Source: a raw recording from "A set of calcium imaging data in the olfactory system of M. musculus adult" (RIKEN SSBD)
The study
In vivo two-photon GCaMP imaging at several levels of the olfactory system (sensory neurons, their axon terminals in glomeruli, mitral/tufted cells). The collection compares activity during nasal airflow (natural breathing, artificial sniffing or continuous flow) and during odors at several dilutions.

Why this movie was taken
It is one odor trial of many, a full-field recording in the olfactory bulb of a living, tracheotomized mouse. GCaMP3 (brighter when calcium rises) reports mitral/tufted cells, inferred to be their dendrites in glomeruli. Odor: nonanone, 1:100 by file name; artificial sniffing, one cycle per 0.6 s (inferred). Odor times are not recorded; onset near 55 s is only inferred from sampled trials of the series, offset unknown. Both panels show the same 509 x 509 µm field. Left: fluorescence in gray. Right: dF/F against the mean of 48-53 s; black no change, red to yellow to white increases, blue to cyan decreases. 88 frames, 0.429 s apart, 39.9-77.3 s of an 81 s recording, 3-frame running mean, spatially smoothed, no motion or bleaching correction. Sniffs cannot be resolved; flicker or banding may be aliasing.

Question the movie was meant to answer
Does calcium signal in this field change around the odor period and, if so, where, when and in which direction?

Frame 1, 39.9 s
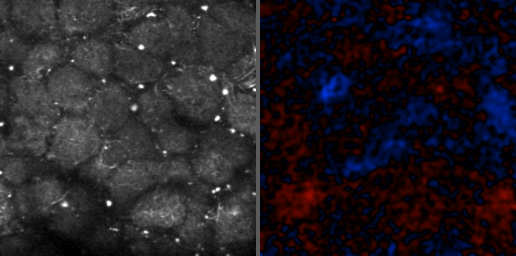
The mitral and tufted cells of the olfactory bulb are idling here, driven by sniffed air alone, before the inferred odor onset near 55 s. GCaMP3 in what are probably their apical dendrites outlines the glomeruli, rounded territories roughly 60-110 µm across. Fine bright threads in some are likely dendritic branches, and the darker seams between them fit periglomerular cell bodies, which lack the sensor, and blood vessels. The small bright spots can't be identified from this frame.

In the mouse, sensory axons expressing the same odorant receptor converge on a glomerulus and release glutamate onto these dendrites, while periglomerular and other local interneurons inhibit them. Airflow itself can drive sensory neurons, so sniffing gives the dendrites a rhythmic baseline. Nonanone, a ketone, should add receptor-specific drive, and the trial asks which glomeruli are then excited or suppressed.

For now calcium is close to its 48-53 s reference. Several patches of about glomerular size, in the upper half and toward one edge, sit slightly below it, while a broad zone lower down sits slightly above. The patches may be ongoing glomerular fluctuations; the broad zone could equally be sniff rhythm aliased by the line scan, or slow drift.

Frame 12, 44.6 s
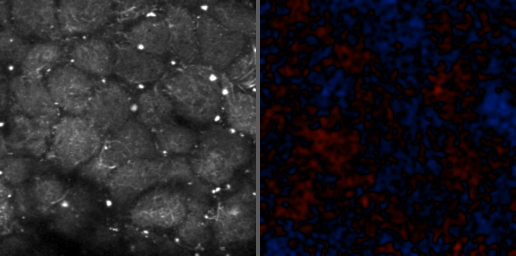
The mitral and tufted cells are still idling, and their calcium wanders weakly around the reference, often one glomerulus at a time. The glomerulus in the upper left that began below reference stayed low for about 3 s and then eased back toward it, while its neighbours did not follow. Other glomerulus-sized territories rose faintly and at different moments, most recently one left of centre. The low patch at the edge nearly vanished, then returned.

This patchiness fits ongoing activity within glomeruli. In other work, sister mitral and tufted cells share sensory input, and electrical coupling and glutamate spillover help synchronize their dendrites, so a glomerulus tends to fluctuate as a unit. Local inhibition could prolong a dip, but these frames cannot show that. The brief changes, including the edge patch, could still be aliased sniffing or noise.

The broad raised zone lower down faded within about a second, so slow drift now looks unlikely there; a brief shared fluctuation or aliasing fits better. Later odor responses must exceed this restlessness.

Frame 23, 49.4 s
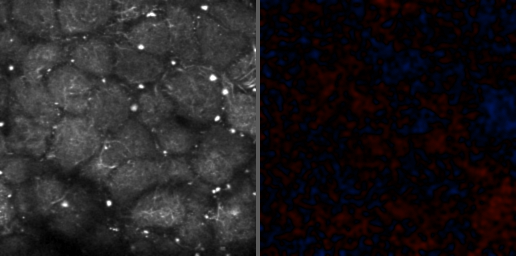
The mitral and tufted cells are still in their pre-odor state, with glomeruli drifting weakly up and down independently. The large glomerulus right of centre stayed slightly raised from 44.6 to about 46.3 s, and a smaller one just below it rose at about 45.5 s; both faded by 47.6 s. Meanwhile a glomerulus near the top dipped from 46.3 s, was lowest around 47.6 s and had nearly recovered by 48.5 s. Its sharp border fits a local fall in dendritic calcium, perhaps through less sensory drive or more periglomerular inhibition, which the frames cannot separate.

The glomerulus at the edge keeps alternating between reference and below it, with dips near 44.6, 46.3, 47.6 and 49.4 s. A 0.6 s sniff sampled at this frame rate would appear as a slow rhythm of about 1.5 s, so these dips are probably aliased sniffing, and this glomerulus's dendrites probably follow the airflow. The same rhythm marks it before the odor in two other trials of this field. In other mice the airflow-driven response differs between glomeruli (PMC13116878). A faint rise in the lower corner is too new to interpret.

The calmer map since 48.5 s need not mean quieter cells, because these frames help define the reference.

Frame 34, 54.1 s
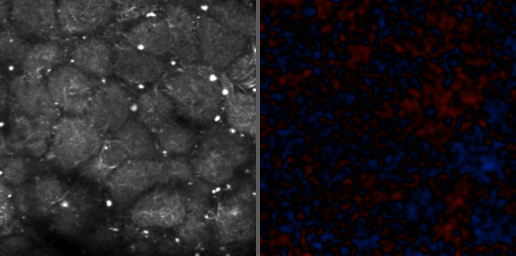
The mitral and tufted cells are still wandering around baseline, with no field-wide change as the inferred odor onset approaches. The clearest swing is in the rounded glomerulus at the lower right, below the large one right of centre. Its dendritic calcium rose almost across its whole outline at 50.2 s, was back near reference by 51.1 s, then fell below it by 53.2 s and is still low. Such a whole-territory change fits shared drive to sister cells, followed by weaker input or local inhibition, though aliased sniffing could also alternate the sign. The rise also falls within the reference period, so it slightly deepens the apparent dip.

Other glomeruli keep their own timing: one near the top, right of centre, dipped from 51.9 to 53.2 s and has since risen slightly, and the lower-corner rise faded by 51.1 s. The large glomerulus is now faintly raised, but no more than earlier fluctuations, so this is not yet an odor response.

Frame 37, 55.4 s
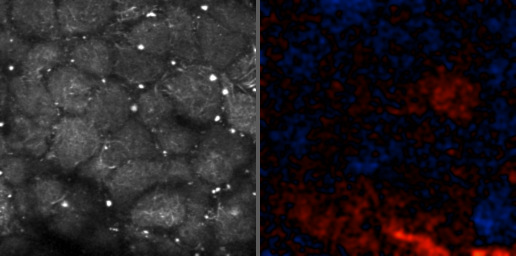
The mitral and tufted cells are probably beginning to respond to nonanone, near the inferred onset. The strongest new rise runs along the lower margin: nearly absent at 54.5 s, faint at 54.9 s and well above earlier fluctuations at 55.4 s. It spreads across several territories and the dark seam, with its brightest part a streak rather than a rounded glomerulus. Shared odor drive is the better reading: the tissue stays in register to within about 0.2 µm, and the same streak rises at onset in two other nonanone trials of this field, though dim areas exaggerate dF/F. In all three trials the rise first fills the field below a level line that differs from trial to trial, as expected if a top-to-bottom scan meets a sudden onset, so this is not a spreading wave.

The large glomerulus right of centre has risen across its outline since 54.9 s, but this continues its earlier weak rise and lies above the level that the onset has reached, so it may still be ongoing fluctuation. The lower-right corner glomerulus has instead stayed below reference since 54.5 s, despite rises nearby. That fits reduced drive or local inhibition, but the dip began before the main rise and may be ongoing fluctuation. The glomerulus above it, low at 54.1 s, had largely recovered by 54.5 s.

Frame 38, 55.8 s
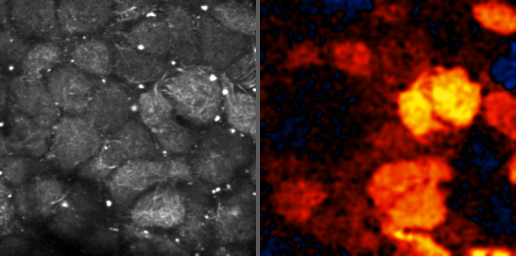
The mitral and tufted cells are now responding strongly, very probably to nonanone: within one frame, dendritic calcium rises across whole glomeruli, well beyond the earlier fluctuations. The large glomerulus right of centre and its smaller neighbour lead, while two adjoining territories below them and others toward the edges rise less. Their fluorescence also brightens directly, and the rises stop at glomerular borders, which argues against tissue movement there. The streak near the lower margin has more than doubled with them while the tissue stays in register, so it is probably odor-driven dendrites too.

Many glomeruli stay near reference, including a group left of centre. This selectivity fits odor-driven glutamate release from sensory axons whose receptors differ in sensitivity to nonanone, though local inhibition could also shape the differences. Frame averaging blurs the onset, so the order among responders is uncertain.

A territory at the right edge, between two responders, dips below reference. The same territory dips at onset in two other nonanone trials, so ongoing fluctuation is unlikely; lateral inhibition or weakened airflow drive could cause it. The lower-right corner glomerulus has instead moved back toward reference, weakening the case for its suppression by odor.

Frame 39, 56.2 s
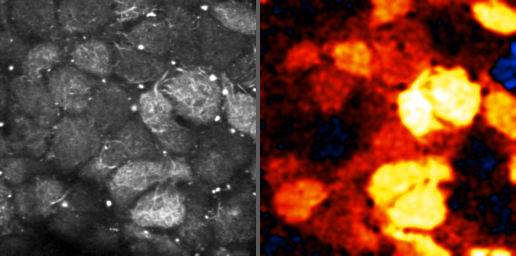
The mitral and tufted cells are still being driven harder, and more glomeruli are joining in. Dendritic calcium climbed further in every strong responder; the two leaders remain highest, and the adjoining pair below them has gained strongly. Weaker rises now fill a glomerulus at the top margin and several territories left of the leaders. One belongs to the left-of-centre group I called unresponsive; the glomerulus below it stays slightly under reference. Stronger receptor input, building over successive sniffs, probably recruits less sensitive glomeruli, though GCaMP3's slow rise and frame averaging could also make weak responses appear later.

The right-edge territory between two responders has fallen further across its outline as they rose. This strengthens the case for odor-linked suppression, through lateral inhibition or loss of airflow drive.

Several small bright spots form gaps in dF/F beside rising dendrites, so their fluorescence is relatively steady, perhaps autofluorescent material or sensor-filled structures with little calcium change.

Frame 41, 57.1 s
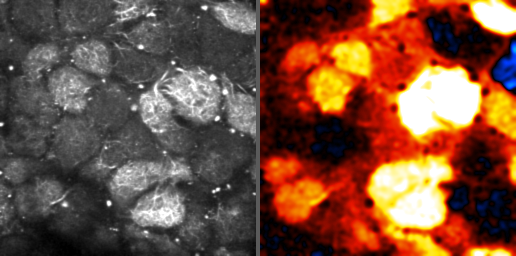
The mitral and tufted cells have mostly reached the peak of their response, and their glomeruli no longer move in step. The lower pair, the right-edge responder and the lower margin crest near 56.7 s and have begun to fall, the margin fastest. The glomerulus left of centre, only weakly active at 56.2 s, instead keeps climbing and has nearly caught up with its upper-right neighbour, which gained mostly by 56.7 s and then levelled off; the late one's dendrites brighten directly. Both carry the same sensor, so slow GCaMP3 kinetics alone are now a poorer explanation. Later receptor recruitment or delayed release from inhibition is possible. The same lag recurs in two other nonanone trials, so it belongs to this glomerulus rather than to chance.

The two leaders now exceed the dF/F scale, but their fluorescence shows the smaller one already level and the large one still creeping up.

The suppressed territory fell further, and a weaker dip appeared from 56.7 s in another one near the upper right, also close to strong responders. Lateral inhibition would fit, but the second dip is still within earlier fluctuations. The glomerulus directly below the late responder stays near or slightly under reference, so recruitment remains selective.

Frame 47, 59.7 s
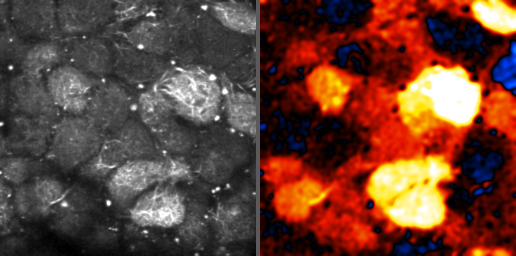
The mitral and tufted cells now split into transient and sustained responders. The upper-right neighbour of the late responder loses most of its dendritic calcium by 58.4 s and falls partly below reference by 59.7 s, while the late responder declines only slowly. The smaller leader drops back into the dF/F scale from about 58.4 s, but the large one beside it stays above it. The responses at the top and lower margins also fade, the latter mostly by 58.0 s.

Because strong responses persist, odor removal alone explains this poorly. Receptor adaptation, presynaptic inhibition of sensory terminals or periglomerular inhibition could each end drive in selected glomeruli; the undershoot favours inhibition or lost airflow drive. In the fading glomerulus, a curved thread stays raised longest, perhaps one cell's dendrite still active, though slight tissue movement could contribute.

The right-edge suppression holds. The upper-right dip has persisted and broadened, so ongoing fluctuation is now less likely there. Another territory, right of the lower pair, has dipped by 59.7 s.

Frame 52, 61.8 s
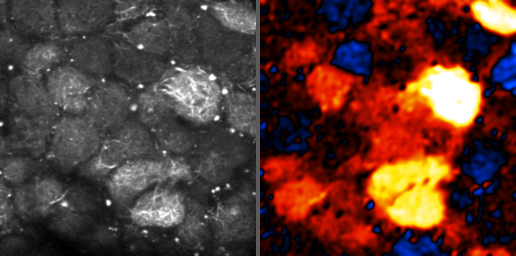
The mitral and tufted cells remain divided: excitation is waning in most responders while suppression consolidates in others. The smaller leader loses most of its remaining dendritic calcium by about 61.0 s, with only the part beside its large neighbour still clearly raised. The large one stays above the dF/F scale, but its fluorescence shows it waning too, by about a sixth since its peak near 57.5 s. The right-edge responder fades almost to reference, and the late responder and lower pair decline more slowly. Such unequal decay suggests different adaptation or inhibition in each glomerulus, and with the large leader falling this gently, odor removal is a poor explanation.

The transient responder beside the late one is now below reference across its whole outline, from about 60.5 s, and its curved thread no longer stands out. This sharply bounded undershoot fits inhibition outlasting excitation, or lost airflow drive, better than bleaching. Calcium also falls further right of the lower pair and at the top and lower margins. The right-edge suppression holds, but the upper-right dip weakens and fragments, so not all suppression is equally stable.

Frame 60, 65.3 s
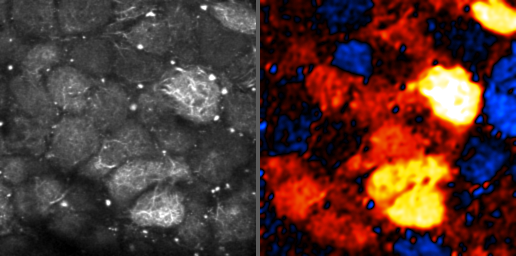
The mitral and tufted cells of the right-edge responder have now reversed from excitation to suppression. Their dendritic calcium, almost at reference at 61.8 s, dips in parts of the glomerulus by 63.1 s, lies below reference across most of it by 63.5 s, and by 64.8 s is lower than in the suppressed territory directly above. After the transient responder beside the late one, this is a second glomerulus to undershoot, but several seconds later. Such staggered reversals fit inhibition outlasting excitation, or sensory input falling below its airflow-driven level, with timing set separately in each glomerulus. In glutamate imaging elsewhere, suppressed mitral/tufted calcium nearly always came with reduced glutamate input (PMC8059884), which favours the second.

The large leader keeps declining, its fluorescence gain now about 70% of its peak near 57.5 s, and from about 63.1 s growing patches within it drop back into the dF/F scale. The late responder and lower pair also fade slowly. With no abrupt shared fall, adaptation under continuing odor looks likelier than odor removal, although slow odor clearance and GCaMP3 decay could blur an offset.

The older suppressed territories largely hold. In the right-edge one the slow ripple expected from aliased sniffing is less than half its pre-odor size, which also fits weakened airflow drive.

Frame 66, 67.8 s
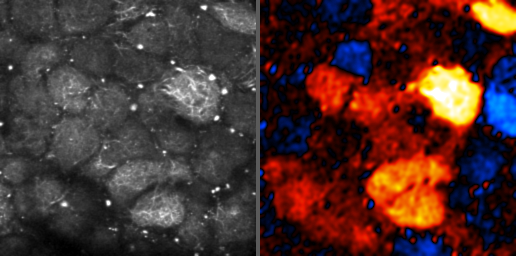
The mitral and tufted cells of the lower responders may now be losing their nonanone drive. Dendritic calcium in the lower pair barely changes from 65.3 to 67.4 s, then falls steeply in both glomeruli within one frame. The weakly active territory just above them drops at the same moment. Such a synchronous fall, unlike the earlier staggered fading, fits a shared cause, most simply odor removal.

The upper responders have not joined. The large leader keeps declining slowly, with more of it back within the dF/F scale, while the late responder and its right-hand neighbour instead turn slightly upward from about 67.4 s. The onset already reached lower lines first, as a top-to-bottom scan would give, and an offset should do the same. A local inhibitory surge could also lower the pair, so the upper glomeruli must follow to support odor removal.

The suppressed right-edge territory is already easing toward reference before this drop, while the right-edge responder below it remains strongly suppressed, so their suppression recovers separately.

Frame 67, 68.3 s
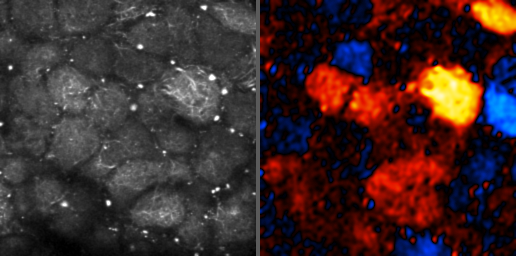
The mitral and tufted cells of the lower pair keep losing calcium quickly, and loss of nonanone drive now looks more likely. Both glomeruli take a second steep step down to a weak rise, and their dendrites dim directly while their outlines stay in place, which argues against sideways tissue movement. Averaging over three frames would turn one abrupt loss of drive into such steps.

The weakly active territories above the pair and toward the lower left also fade, so a surge of inhibition confined to the pair explains less than a shared loss of input. The large leader now drops almost entirely back into the dF/F scale, and the responder in the upper corner loses over a quarter of its signal. These upper glomeruli trail the pair by about one frame, which a top-to-bottom scan could produce by itself.

The late responder and its right-hand neighbour hold the small gain they began at about 67.4 s, although they lie level with the leader. Scan order therefore cannot explain their persistence; lingering drive or lifting inhibition is possible, and odor removal remains unproven. The right-edge territory keeps easing toward reference, whereas the right-edge responder sinks further.

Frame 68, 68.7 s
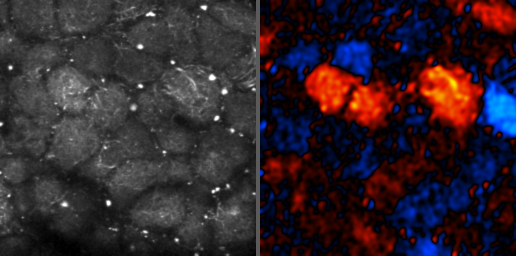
The mitral and tufted cells of the upper responders now lose drive too, the test I set for odor removal. Dendritic calcium in the large leader falls steeply across its whole outline and its dendrites dim directly; the upper-corner responder drops just as sharply. In the lower pair, the upper glomerulus is almost at reference and the lower one has slipped below it. This near-simultaneous loss in separated glomeruli makes the end of nonanone delivery the likeliest cause, and the new undershoot suggests inhibition outlasting excitation or weakened airflow drive.

The late responder and its right-hand neighbour move the other way: since 66.9 s the late one has climbed from about 26 to 38% and its neighbour from 26 to 35%, just as the strong responders collapse. The same bump at the collapse recurs in two other nonanone trials. Inhibition lifting as other glomeruli fall silent would fit, as would receptors that respond better as a strong odor thins out; slow GCaMP3 decay cannot make a signal rise.

The first suppressed right-edge territory is near reference, while the reversed responder below it stays low. A new dip appears beside the suppressed transient responder, in a glomerulus that was moderately excited during the odor, so it too undershoots as drive ends.

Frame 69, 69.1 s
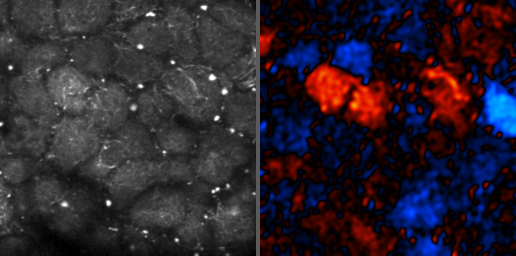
The mitral and tufted cells are moving further into their off-response, at different rates in different glomeruli. The large leader takes another steep step, with most of its dendrites now only weakly above reference, and the upper-corner responder is nearly back to it. A curved thread in the leader, also visible as a bright dendrite in raw fluorescence, stays raised longer than its surroundings. It may belong to a cell that stops firing later, or simply be less diluted by neighbouring neuropil; slight movement could also contribute.

The lower glomerulus of the lower pair falls further below reference, making its undershoot clearer, while the upper one settles close to reference. Inhibition outlasting excitation, or weakened airflow drive in sensory neurons just exposed to nonanone, would both fit.

The late responder and its right-hand neighbour remain strongly raised with little decline, so their persistence is no longer a one-frame lag. The dip beside the suppressed transient responder also persists, and the right-edge responder stays deeply suppressed.

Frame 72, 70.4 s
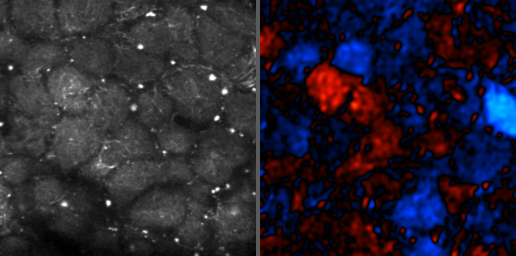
The mitral and tufted cells of the large leader have now finished their odor response. Most of the glomerulus falls to a weak trace at 69.6 s and to around reference by 70.0 s, with shallow dips in parts. Its curved dendrite fades about one frame later than the surrounding neuropil and leaves only fragments, so any extra activity there was brief.

The late responder and its right-hand neighbour now decline too, but gradually, and remain clearly raised. Their decay contrasts with the leader's collapse, which fits residual nonanone at sensitive receptors or prolonged dendritic firing; the frames cannot separate these.

The glomerulus directly below that neighbour, the weakly active territory above the lower pair, lost its odor response with the pair and was near reference at 69.1 s. It is now re-excited across much of its area, rising by 70.0 s and a little more by 70.4 s. The same glomerulus rises again just after the collapse in two other nonanone trials, so this off-rise is odor-linked rather than ongoing fluctuation. Release from inhibition could cause it, but the right-edge responder and the transient responder remain suppressed, so disinhibition is not general.

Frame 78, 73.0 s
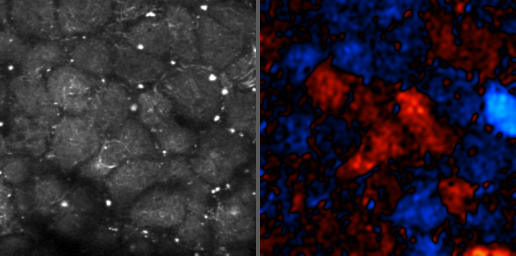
The mitral and tufted cells are now re-exciting in a few glomeruli several seconds after the likely odor end. In the small glomerulus bordering the large leader on the left, the smaller leader of the odor response, a short thread brightens from about 71.3 s. By 73.0 s calcium jumps across the whole glomerulus, and the territory below it rises too. The small glomerulus's dendrites brighten directly, while the leader stays slightly below reference. It re-excites a few seconds after the collapse in two other nonanone trials as well, so this is a delayed off-response rather than a chance burst. A rebound as inhibition lifts, or residual nonanone, would fit; the thread may be an early active dendrite, but slight movement could mimic it.

The off-rise below the late responder's neighbour strengthens until about 72.1 s, then holds. Other rises grow near the lower right and at the lower margin, where movement remains possible. The upper-right territory that dipped weakly during the odor now stands slightly above reference.

The late responder fades slowly and its neighbour almost completely. Suppression eases in the transient responder but stays deep in the right-edge one, so recovery remains glomerulus-specific.

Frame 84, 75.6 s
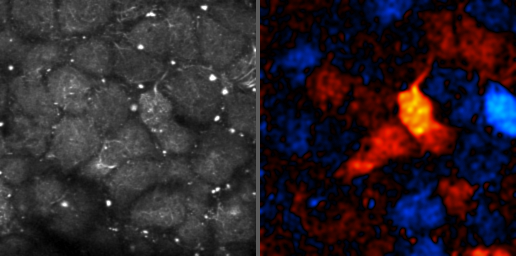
The mitral and tufted cells of the small glomerulus beside the large leader are sustaining a strong late excitation. Its dendritic calcium climbs from 73.0 to about 74.7 s, then levels off at roughly +60%. The climb comes in steps, at 73.0 and 74.7 s, spaced as aliased 0.6 s sniffs would be, and the other two nonanone trials show the same stepping. A single brief burst now fits poorly, and intrinsic bursting less well than sniff-paced input, such as residual nonanone or airflow drive unmasked as inhibition lifts.

A thin process at its top, faint by 73.9 s, brightens with it in both panels. It is probably the apical dendrite of a cell serving this glomerulus. A faint thread already lay there before the odor, so its apparent lengthening reflects calcium crossing the detection level rather than growth.

The territory below rises less, and the off-rise at lower left strengthens slightly. The upper-right territory that dipped during the odor keeps rising above reference. The late responder keeps fading. The transient responder has largely recovered to reference, whereas the right-edge one remains deeply suppressed, so recovery is still glomerulus-specific.

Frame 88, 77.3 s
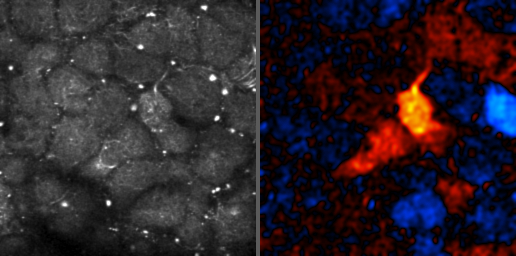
The mitral and tufted cells end the recording only partly recovered, with late excitation persisting beside suppression. Dendritic calcium in the small glomerulus beside the large leader takes another step up at 76.0 s, to about +76%, and has slipped back to about +62% by 77.3 s. This fits sniff-paced firing sustained over several seconds, but so short a fall cannot establish its end. Its apical process stays raised without lengthening, which supports an existing dendrite filling with calcium rather than growth.

The late responder has faded almost to reference, roughly 9 s after the likely odor end, while the off-rise at lower left persists. Since one fades as the other holds, residual nonanone shared by both explains this poorly, unless their receptor sensitivities differ; altered inhibition or intrinsic firing is possible.

The right-edge responder remains deeply suppressed, and since about 70 s it has been flat. The rhythm it carried before the odor, probably aliased sniffing, is gone, although the territory above it still shows one, so airflow continues. Its cells have probably lost their airflow drive or been silenced.

Calcium therefore did change around the inferred odor period: selectively by glomerulus, in both directions, and with aftereffects that outlast the drive. Two other nonanone trials of this field repeat nearly the same sequence, so chance fluctuation is ruled out, but without recorded odor times or an odor-free trial, attribution to nonanone itself remains very probable rather than proven.

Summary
Mitral and tufted cells receive receptor-specific sensory input within glomeruli, where local interneurons can restrain them. Here GCaMP3 probably reports calcium in their apical dendrites. From 39.9 to about 54.5 s, sniffed air alone accompanied weak, largely independent fluctuations among glomeruli, one of them with a rhythm that fits aliased sniffing. At 54.9-55.8 s, calcium rose sharply in selected glomeruli, led by the large one right of centre and its smaller left neighbour, while a right-edge territory dipped. By 57.1 s a glomerulus left of centre had joined late, while most others were at or just past their peak.

Responses then diverged. A transient responder fell below reference by 60.5 s and the lower right-edge responder by 63.5 s, whereas the large leader and lower pair declined slowly but stayed active. Between 67.8 and 69.1 s these sustained responders collapsed nearly together, about 12.5 s after onset, probably because nonanone ended. The late responder and its neighbour rose briefly at that moment, and the late one then faded over about 9 s. The smaller leader rose again from 71.3 s, and suppression persisted at the right edge to 77.3 s. Differences in receptor drive, adaptation and inhibition could produce this diversity.

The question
The movie answers clearly that calcium changes around the inferred odor period, but only partly that nonanone causes it. Compared with 39.9 s, the 55.8 s frame shows glomerulus-shaped increases far above earlier fluctuations, chiefly right of centre, in the lower pair and at the upper-right corner. At 61.8 s strong increases coexist with sharply bounded decreases near the top, right edge and lower right. By 69.1 s most excitation has gone, while 77.3 s shows late excitation beside persistent suppression. Direct brightening and dimming of dendrites support real calcium changes. Two other nonanone trials of this field repeat the same glomeruli, directions and order, with onset and collapse within about 1 s of these, whereas the fluctuations just before onset do not repeat. The lower-margin streak repeats too, in steady tissue, so it is probably odor drive. Odor timing is still unrecorded, and no odor-free trial shows what a change in flow alone would do.

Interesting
1. The smaller leader responds twice: it rises at 55.8 s, fades by about 61 s, then re-excites from 71.3 s to the end. Both rises recur in the other two trials, so the second is a reproducible off-response. Its sniff-like steps suggest paced input, from residual odor or unmasked airflow drive, more than intrinsic bursting, but the cause is unsure. Timed odors of varied duration and blank trials, with local GABA receptor block, would test it.

2. The right-edge responder switches from excitation to suppression, about 40% below reference to 77.3 s, and loses the rhythm, probably aliased sniffing, that it carried before the odor. Lost airflow-driven input or strong inhibition could silence it; in other work suppressed mitral/tufted calcium nearly always came with reduced glutamate input (PMC8059884). The reversal is clear, the mechanism is not. Imaging sensory terminals in the same glomerulus and pausing airflow would separate them.

3. The late responder and its right-hand neighbour outlast the leader's collapse and gain about 10 percentage points during it, in all three trials. Inhibition lifting as strong responders fall silent, or sensitive receptors detecting thinning odor, would fit. I am sure of the delay, since the leader falls fast with the same sensor. A photoionization detector, a dilution series and paired terminal imaging would help.

